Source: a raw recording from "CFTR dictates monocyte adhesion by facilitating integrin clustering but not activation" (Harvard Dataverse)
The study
The authors ask how the cystic fibrosis channel CFTR bears on monocyte adhesion and on the integrins involved. Flow-chamber recordings were made on three days, with or without the chemokine CCL2 and with 0, 10 or 50 µM CFTR inhibitor.

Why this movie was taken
It is one of several fields recorded with CCL2 and 10 µM inhibitor (compound and timing not recorded). Monocyte source is not recorded for this assay; other folders use human blood monocytes. The paper describes a chamber coated with P-selectin and ICAM-1. Single-panel transmitted light with DIC-like relief, no fluorescence; integrins are not labelled. Dark bands at top and bottom appear to be the channel walls. Flow is inferred to run right to left; shear stress and time since flow began are unknown. No addition during the movie is recorded. 512 x 512 px, about 0.97 µm per pixel (inferred). 200 frames, 0.3 s apart, 0 to 59.7 s; every third raw frame, no registration or shading correction. The frame rate comes from the authors' sheets; no clock is printed. 'Rolling' names the assay, not each cell's behaviour. Cell density differs between fields.

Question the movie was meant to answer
How do monocytes move along, attach to or leave the surface under flow with CCL2 and 10 µM CFTR inhibitor?

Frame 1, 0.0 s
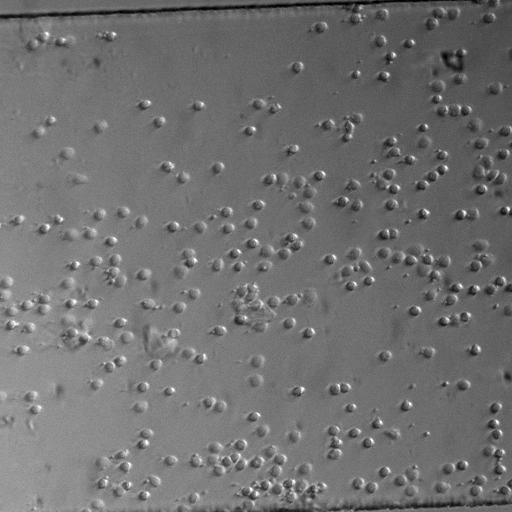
Monocytes are being carried over a surface reported to present P-selectin and ICAM-1, a stripped-down version of inflamed endothelium. In general, PSGL-1 on the monocyte forms short-lived bonds with P-selectin, and as bonds break at the rear and form at the front, the cell rolls. CCL2 acting through the Gi-coupled receptor CCR2 then drives talin and kindlin to activate integrins. Of these, the β2 integrins LFA-1 and Mac-1 bind ICAM-1 and can convert rolling into arrest. The experiment asks whether blocking the anion channel CFTR changes that step. In other work, CFTR-deficient monocytes activate their integrins but fail to cluster them, and adhere poorly [PMC13685610], so an effective block should weaken firm arrest and leave more cells rolling; whether 10 µM is enough is not known here.

The surface is already well populated: a couple of hundred cells, roughly 10 µm across, lie singly, in pairs and in short chains. Chains might reflect cells capturing one another, or simply crowding. Most are compact, round and sharply shaded, while others look broader and fainter, either because they have begun to flatten or because they sit at a different focal height. Tiny bodies beside some cells may be platelets or fragments, and a few clumps include debris. One frame cannot separate arrested cells from rolling ones; displacement along the inferred flow will.

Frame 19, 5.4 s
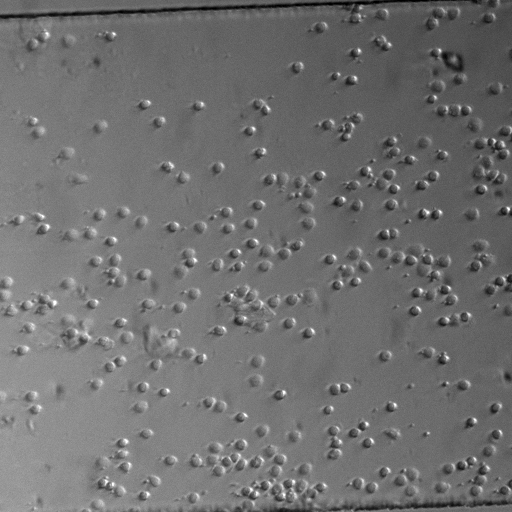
The monocytes now divide into a firmly held majority and a rolling minority. Most keep their positions for 5.4 s, while scattered compact cells advance steadily along the inferred flow, from about 5 µm to 30 µm, or roughly 1–6 µm/s. Neighbours in the same stream differ severalfold, so speed probably reflects each cell's bond number and turnover more than flow alone. Motion this slow and continuous fits P-selectin–PSGL-1 rolling; freely carried cells would normally move much faster.

The broad, faint cells stay put, which favours the idea that they have begun to spread after integrin-mediated arrest. Yet many compact cells are also stationary, so arrest does not require visible flattening. Some chains are only passing contacts: one compact cell rolls away from a broad neighbour and reaches another stationary cell, suggesting crowding rather than lasting cell–cell adhesion. Arrest under CCL2 and inhibitor is therefore common but incomplete; without controls, neither treatment can be credited.

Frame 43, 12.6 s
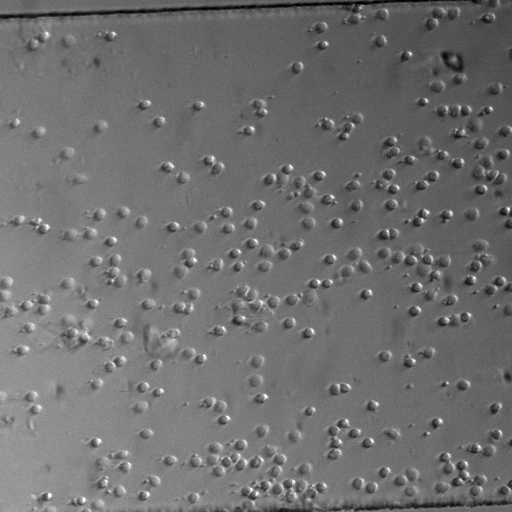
Rolling continues through selectin-type bonds that form and fail in bursts, while the arrested majority, including almost all the broad, faint cells, holds position. One compact monocyte averages about 7 µm/s but alternates near-pauses with larger jumps, as expected if chance bond losses leave few tethers until new ones catch. Another covers roughly 75 µm at about 10 µm/s, which extends the earlier speed range upward; it brushes past a stationary cell and keeps rolling, so contact with an arrested neighbour does not by itself make it stop.

Exchange with the stream is also visible. At 7.5 s a compact cell appears just downstream of a fixed tiny body, where no upstream cell could have rolled from, then creeps on in uneven steps; by 8.4 s another appears against a broad cell. Both are probably fresh captures, perhaps helped by what already sat there. Two compact cells toward the upper wall, which had rolled about 35 and 23 µm since the start, vanish between 5.7 and 6.6 s, the first blurring as it goes: rollers losing their last tethers. No clear roll-to-arrest conversion is seen, so the arrested cells may largely have stopped before recording began.

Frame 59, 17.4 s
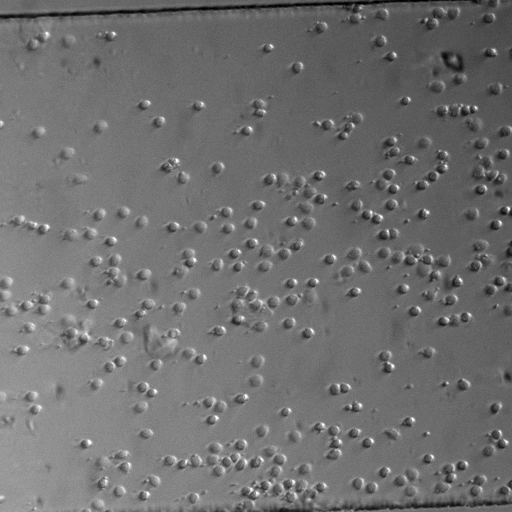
The rolling monocytes are probably turning as they travel, as bond exchange predicts: new P-selectin bonds form ahead while old ones break behind. One compact cell advances about 20 µm carrying a tiny body that shifts from its leading side to its upstream edge, so the body appears to go around with the cell instead of sliding along with it.

Bond turnover differs even between neighbours. Two cells that start nearly touching separate as the leader covers about 22 µm and the follower about 14 µm. Another compact cell rolls about 45 µm and passes a broad, stationary monocyte without staying.

A different roller slows against a stationary cell and remains there for the last second or so. This is a candidate for arrest, but steric blocking or a chance run of selectin bonds would look the same. The broad cells still hold, so any integrin-supported adhesion withstands the flow, while many compact cells have not made that transition.

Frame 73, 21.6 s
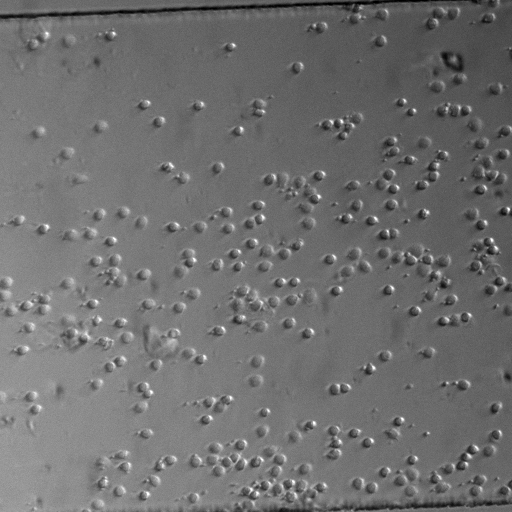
Selectin-type rolling continues in bursts, now with a clearer loss from the surface. In a pair of compact monocytes, the leader stalls for about a second, then covers roughly 16 µm in the last 1.5 s, while its follower creeps about 6 µm in all. A pause like this can come from a chance run of bonds, so stalling alone is weak evidence of integrin arrest.

Another compact cell slips off a broad, stationary monocyte and rolls away at about 4 µm/s, again making the contact look incidental. A third, toward the upper wall, creeps 3–4 µm until 18.6 s, is found blurred about 45 µm downstream at 18.9 s, holds there for one more frame and is gone by 19.5 s: its tethers failed, a new one caught briefly, and that failed too. Conversely, a compact cell appears within a stationary group at 20.4 s, a probable capture, perhaps aided by those cells.

Nearly all broad cells remain fixed. Detachment therefore comes from the weakly held rolling pool, while the arrested population resists flow.

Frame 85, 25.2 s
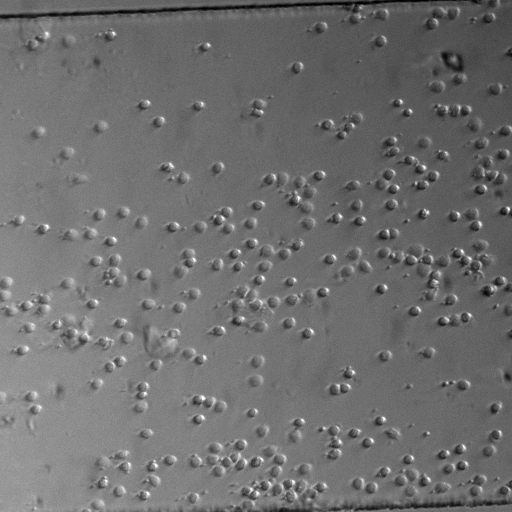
Rolling, skipping and slowing are all visible this interval, and the slowing happens mostly where rollers meet stationary cells. A compact monocyte that had rolled up against a held one leaps about 16 µm past it between 22.5 and 22.8 s, leaving that cell in place. It then creeps about 9 µm, skips again near 24.3 s and slows beside another held pair, as expected when a few tethers fail together and new ones catch.

Upstream of a row of broad cells, another compact monocyte covers about 23 µm in 1.8 s, then only about 9 µm in the next 1.8 s as it nears the row. Elsewhere a cell creeps until 24.0 s, jumps about 7 µm, and halts against a broad cell. Obstruction or disturbed flow could explain both, so neither proves arrest. Contact is also not decisive: one roller passes two held neighbours, travelling about 29 µm. Nearly all broad cells remain anchored; no clear capture is seen.

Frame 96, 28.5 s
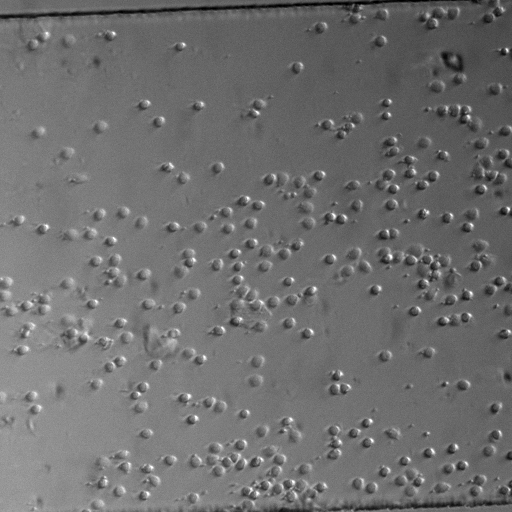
Bond turnover keeps sorting the rolling monocytes, and crowding now brakes some of them and frees none of the anchored cells. One compact cell closes on a creeping neighbour at about 12 µm/s. Once they touch at 27.0 s, the pair barely moves for 1.5 s. Because the leader was already slow, simple blocking or shelter from flow explains this at least as well as integrin activation.

Elsewhere, two compact cells pause beside a cluster until 27.6 s, then both shift nearly 20 µm by 27.9 s, suggesting that several tethers failed together before new ones caught. One of them probably skips on: a bright body lies smeared over the next held cells at 28.2 s, and by 28.5 s a compact cell sits on a broad monocyte roughly 40 µm farther downstream. Another roller slips off a stationary neighbour and moves on.

A compact cell also leaves a broad-cell group while tiny bodies remain there, so those bodies were not all attached to it. Almost all broad cells still hold, consistent with a stronger, probably integrin-supported adhesion.

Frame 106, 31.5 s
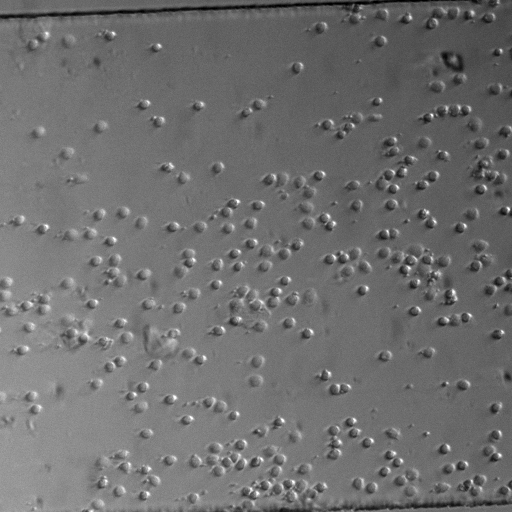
Rolling monocytes keep moving by skip and catch, and what they touch shapes their timing without deciding their fate. One compact cell creeps beside a row of three held cells, skips nearly 20 µm between 30.0 and 30.6 s, then slows to a creep again. That pattern is what a handful of P-selectin bonds failing together and then re-forming would give. Another threads past broad monocytes, dwells near one for over a second, then jumps roughly 20 µm to beside a stationary cell.

Contact also steers rollers. A follower swings around a slowly creeping leader, so that pair is not rigidly bonded. Elsewhere a roller closes on a held cell and overlaps it by 31.5 s, too recently to call arrest.

The compact cell seen on a broad monocyte at 28.5 s slips off within about 0.6 s, leaving that monocyte in place, so the perch was transient. The anchored population again shows almost no loss, and no roller clearly converts to arrest.

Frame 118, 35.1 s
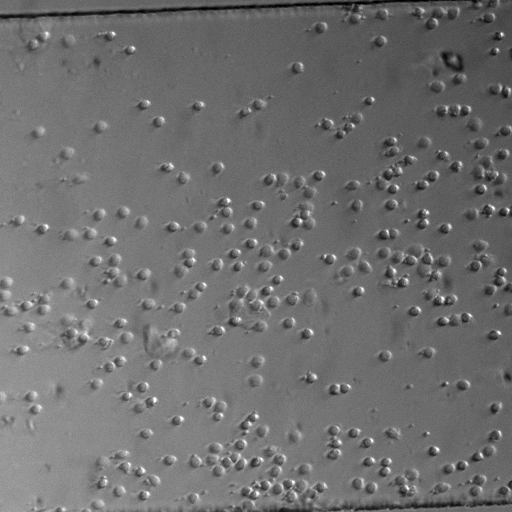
Weakly tethered monocytes are still being lost to the stream, while nearly all the broad, anchored cells hold. Upstream of a small cluster, a compact roller that had been on the surface since about 19 s blurs at 31.5 s as it skips about 10 µm, creeps about 5 µm beside a broad cell, then is gone at 34.2 s: slow rolling for 15 s had not secured it. The roller that had skipped past the row of three creeps about 17 µm, then also vanishes by 33.9 s, without a plausible downstream match. In the other direction, a compact cell appears beside a broad one between 33.3 and 33.6 s, a probable capture.

Another compact cell leaves a crowded group and slows from about 10 to 2 µm/s on open surface. Blocking cannot easily explain this; added selectin bonds or early integrin engagement could, but it has not clearly stopped. Elsewhere, one member of a rolling pair overtakes the other beside broad cells, covering about 32 versus 19 µm, again showing independent bond turnover.

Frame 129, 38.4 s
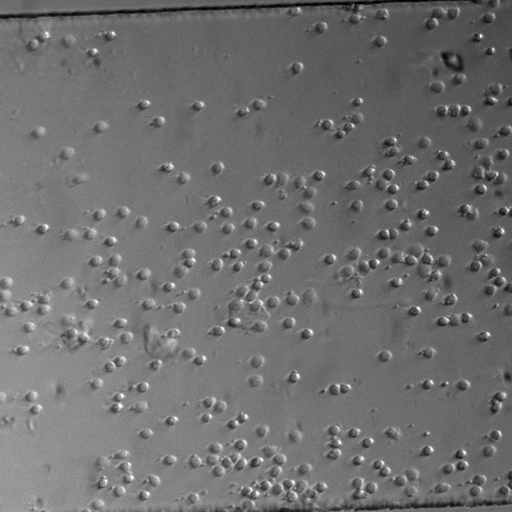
The weakly held pool again gains and loses monocytes, while the broad, anchored cells barely change. Between 36.3 and 36.6 s a compact cell appears just downstream of a stationary tiny body, with no nearby roller to supply it, so it was probably captured from the stream. It then creeps about 8 µm in 1.8 s while slowing, as expected if bonds accumulate after the first tethers. If the body is a platelet, its own P-selectin could have helped, but that is a guess.

Elsewhere a compact cell creeps about 20 µm past a broad neighbour, then vanishes between 37.8 and 38.4 s. A faint streak lies just downstream, consistent with a cell swept off faster than the exposure can freeze, though it could be another passing cell.

Compact monocytes also leave groups of broad cells that stay behind, and one stalls against the next group after about 17 µm. These contacts still delay rollers without securing arrest.

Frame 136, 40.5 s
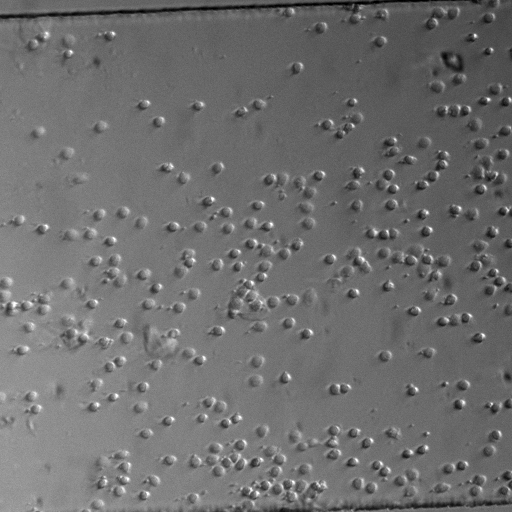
Stalls against held neighbours again prove reversible: rollers get past obstacles without converting to arrest. One compact monocyte creeps about 9 µm toward a held pair, then between 40.2 and 40.5 s it is replaced by a cell on the pair's downstream side, about 25 µm on. Most simply this is one monocyte that lost nearly all its tethers, swept past at near free-flow speed and was recaptured, although loss of one cell and capture of another would look similar. The held pair does not move.

A second compact cell sits still beside a broad monocyte until 39.0 s, then edges onto it and overlaps it, so that pause was not firm arrest. Near the upstream edge, one of two touching cells travels about 40 µm in bursts, resting between 39.0 and 39.6 s, while the other stays.

A central clump also gives way a little between 38.4 and 39.0 s: the sheet around it goes from angular to rounded as a compact cell on its downstream edge shifts about 6 µm. The sheet may be dying-cell membrane, DNA or matrix under tension; perhaps a passing cell struck it. Nearly all broad cells remain anchored, consistent with integrin-supported adhesion that these passing contacts do not disrupt.

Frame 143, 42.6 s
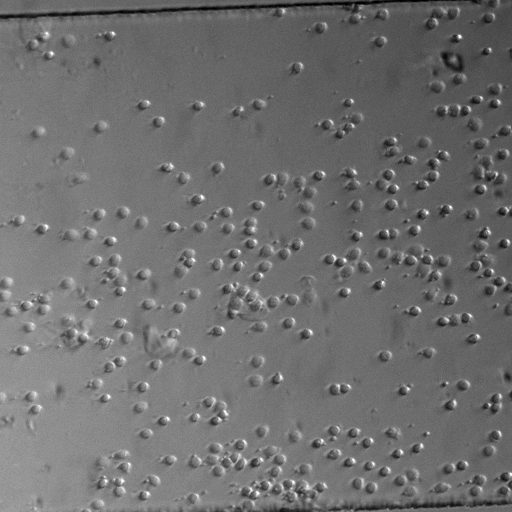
Rolling monocytes again slip out of cell groups that stay behind, so the groups hold them up without capturing them. One compact cell sits among broad neighbours until 40.8 s, covers about 8 µm by 41.1 s, then slows and ends against a held compact cell. That halt is too recent to separate blocking from adhesion. Another leaves the downstream edge of a clump after about 41.1 s, and a third rolls about 15 µm off a held partner. Others creep on open surface at only 3–5 µm/s, so slow rolling does not require an obstacle and probably reflects more simultaneous P-selectin bonds.

Nearly all broad cells hold, with one qualification to earlier notes. A very faint, cap-shaped body that could pass for a broad cell drifts about 25 µm in 2.1 s and reaches a faint stationary one. It may be a damaged cell, membrane debris or an out-of-focus cell; faintness alone therefore does not identify integrin-supported spreading.

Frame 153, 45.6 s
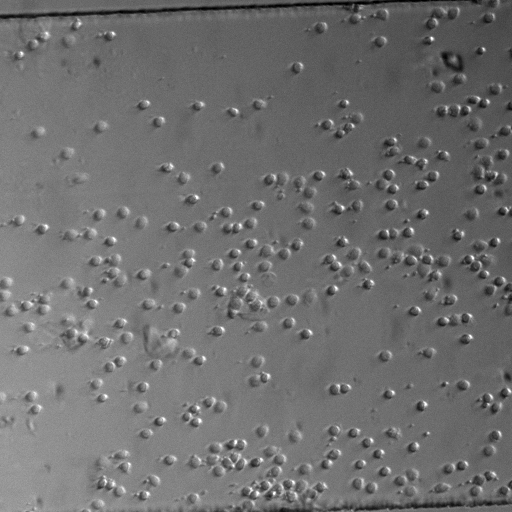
Rolling monocytes still differ in how tightly they hold, and one now slows where nothing blocks it. This compact cell moves about 16 µm in the first half of the interval and 11 µm in the second, falling from roughly 10 µm/s to 1–2 µm/s on open surface. Accumulating P-selectin bonds or early integrin engagement could both brake it, but the slow phase is too short to call arrest.

A nearby roller creeps, then jumps about 7 µm between 44.1 and 44.7 s. It leaves behind a tiny body that had lain beside it, so that body is attached to the surface rather than to the cell. Other rollers end against a held compact cell or overlapping a broad one, again without proof of arrest.

The faint cap-shaped body from the last note does not stop at its stationary neighbour. It drifts on almost uniformly at about 13 µm/s, without skip-and-catch bursts, favouring a damaged cell or membrane debris with little specific bonding. Nearly all broad cells stay anchored.

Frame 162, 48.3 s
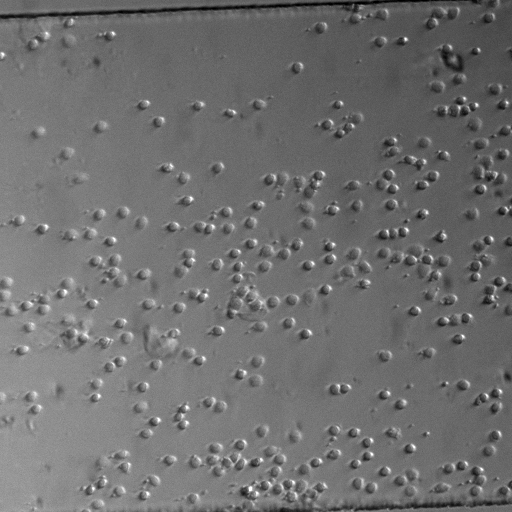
A rolling monocyte now shows the clearest slowing yet without an obstacle. It creeps beside a compact neighbour, skips about 20 µm between 46.2 and 46.5 s, then advances only about 3 µm in the next 1.8 s on open surface. Losing and regaining P-selectin bonds explains the skip. The near-stop could reflect many new selectin bonds or early integrin engagement, but it is still a slow creep rather than proven arrest.

The reverse also occurs: a compact cell bearing tiny bodies barely moves until about 47.4 s, then covers about 13 µm by 48.3 s, so a pause near two seconds remains reversible. Another slips off a broad monocyte and travels about 24 µm. One compact cell disappears from an upstream group after about 46.5 s without a clear downstream match, probably detaching.

The faint cap-shaped body averages only about 7 µm/s and now lies against a compact cell, so its earlier uniform drift did not persist. Nearly all broad cells hold.

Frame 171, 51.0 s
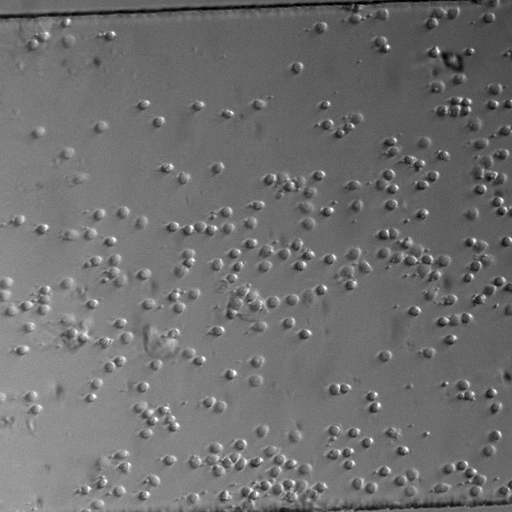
The weakly held pool loses a monocyte whose stall had come to look like anchoring. In a row of three, the upstream member is a roller that crept up to a held pair and stopped against it by about 46.8 s. It stays there until 50.1 s, is faint at 50.4 s and gone by 50.7 s, while the held pair stays. More than three seconds of rest against neighbours was therefore blocking or a run of weak bonds, and lack of motion does not prove integrin-supported arrest in compact cells. At 50.7 s a compact cell appears in a line of cells some 180 µm downstream at the same level: a capture, perhaps of that same monocyte.

Nearby, a roller barely moves until 48.6 s, skips about 22 µm by 49.2 s, then creeps some 10 µm along a group of broad cells, consistent with tethers failing and re-forming. Another creeps about 12 µm past the edge of a different broad group. A third advances about 17 µm and ends against a held cell, too briefly to call arrest.

Near the lower wall side, a small cluster of compact cells loosens between 49.2 and 49.8 s and gains one member, probably by capture. The cap-shaped body has passed its compact neighbour, so that contact was also transient. Nearly all broad cells hold.

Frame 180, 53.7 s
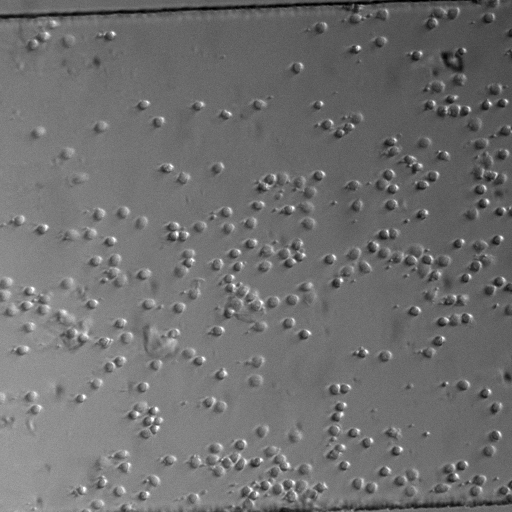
Rolling monocytes are now piling up around held cells, which gathers them without clearly arresting them. In the earlier row of compact and broad cells, one compact cell slips beside a held compact neighbour. A second skips about 19 µm past a broad cell between 52.2 and 52.8 s and lodges against them, making a trio. The cluster that had loosened toward the lower wall also repacks, so such groups probably form by obstruction and local flow as much as by lasting cell–cell adhesion.

Two touching cells wait until 51.6 s, leap 10–20 µm within 0.3 s, then creep and swap lead, consistent with independent tether failure. In the upper part of the channel, a partner rolls about 29 µm away from a cell that stays.

A compact cell carrying tiny bodies appears by 52.8 s just downstream of a broad one and creeps about 9 µm, probably a capture. Another is seen at 52.8 s but not at 52.2 or 53.4 s, suggesting a very brief tether. Nearly all broad cells hold.

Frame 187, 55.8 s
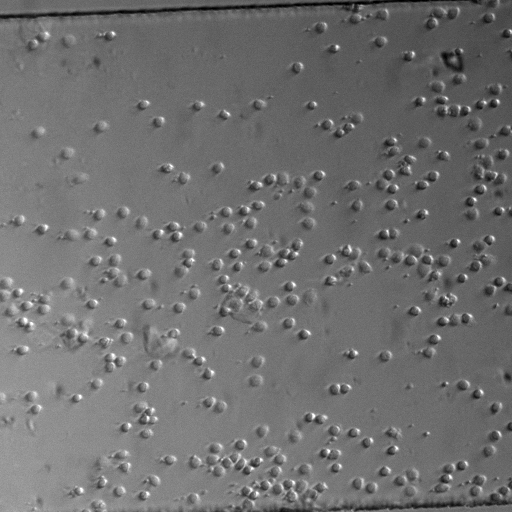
Rolling monocytes still lose and regain tethers in bursts, sometimes two together. Two touching compact cells lie roughly across the flow until 54.0 s. By 54.3 s they have leapt about 10 and 18 µm and turned to lie nearly along it. They then creep only about 7 µm in 1.5 s, still touching. Near-simultaneous release and continued contact suggest some coupling, either weak cell–cell adhesion or local flow, so chance independent tether loss is not the only explanation.

Near a row of held cells, a roller held up at a broad, faint cell blurs as it slips past, is sharp again about 10 µm on by 54.0 s, and creeps roughly 7 µm more: a skip and re-catch, not a fresh capture. Upstream, another roller carrying tiny bodies reaches a broad cell and rides onto it by 54.0 s. A further roller crosses a broad cell without dislodging it or stopping. A third creeps until 55.2 s, then appears to skip about 35 µm by 55.8 s past a held neighbour.

The seven-cell cluster toward the lower wall shifts and seems to shed one compact member. Nearly all broad cells remain anchored.

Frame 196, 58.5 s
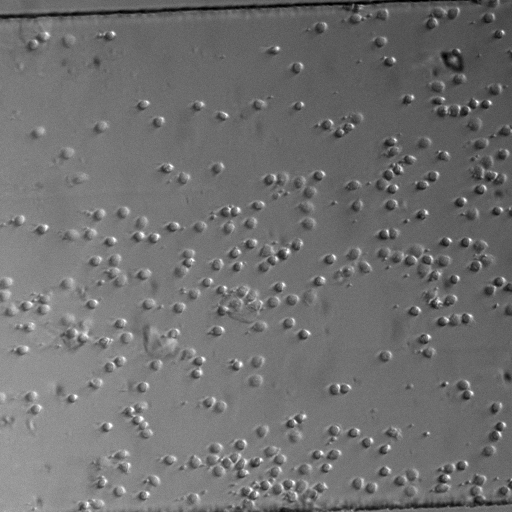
Rolling monocytes keep losing and regaining tethers, and one probably skips far at close to stream speed. A compact cell bearing tiny bodies vanishes between 55.8 and 56.4 s as a similar cell appears about 100 µm downstream beside a broad one. That cell then creeps some 9 µm by 58.5 s, as expected after recapture, though loss of one cell and capture of another would look alike.

A touching pair, probably the one that leapt together in the last note, now separates: the leader moves off by 56.4 s, while its follower holds until 57.6 s, blurs in a skip at 58.2 s and rejoins it. This weakens the idea of firm coupling; independent tethers plus obstruction suffice.

Two members of a trio roll about 20 µm away from the third, which stays, and another group sheds a compact cell. Nearly all broad cells remain anchored, and still no roller clearly converts to firm arrest.

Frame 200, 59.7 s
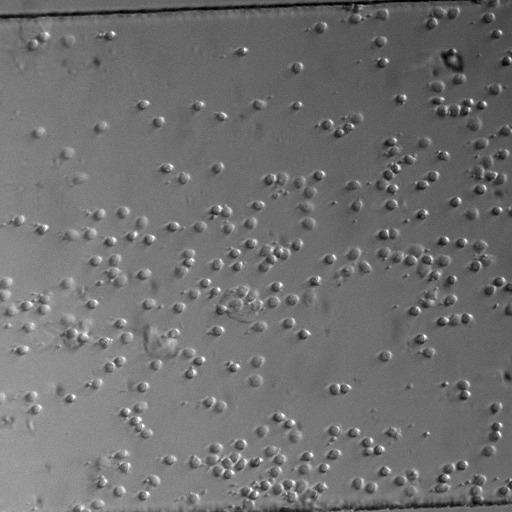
Rolling monocytes climb over or around held cells as bonds fail and re-form. Beside one stationary monocyte, a compact cell waits until about 58.8 s, overlaps it at 59.4 s and lies on its downstream side by 59.7 s, having covered about 19 µm. In a pair toward the lower wall, the upstream cell swings past its nearly fixed partner, moving about 20 µm by 59.1 s, then stalls. Both contacts delay rollers without binding them firmly.

Near the upper wall, another cell travels about 30 µm almost evenly at 25 µm/s, the fastest sustained rolling noted so far; it probably holds few, brief P-selectin bonds. A compact cell appears beside held neighbours around 59.4 s, possibly a capture.

Nearly all broad cells remain anchored. Across the minute, this field shows stable adhesion alongside dynamic rolling, with no unequivocal roll-to-arrest conversion. Crediting CCL2 or CFTR inhibition would require matched controls.

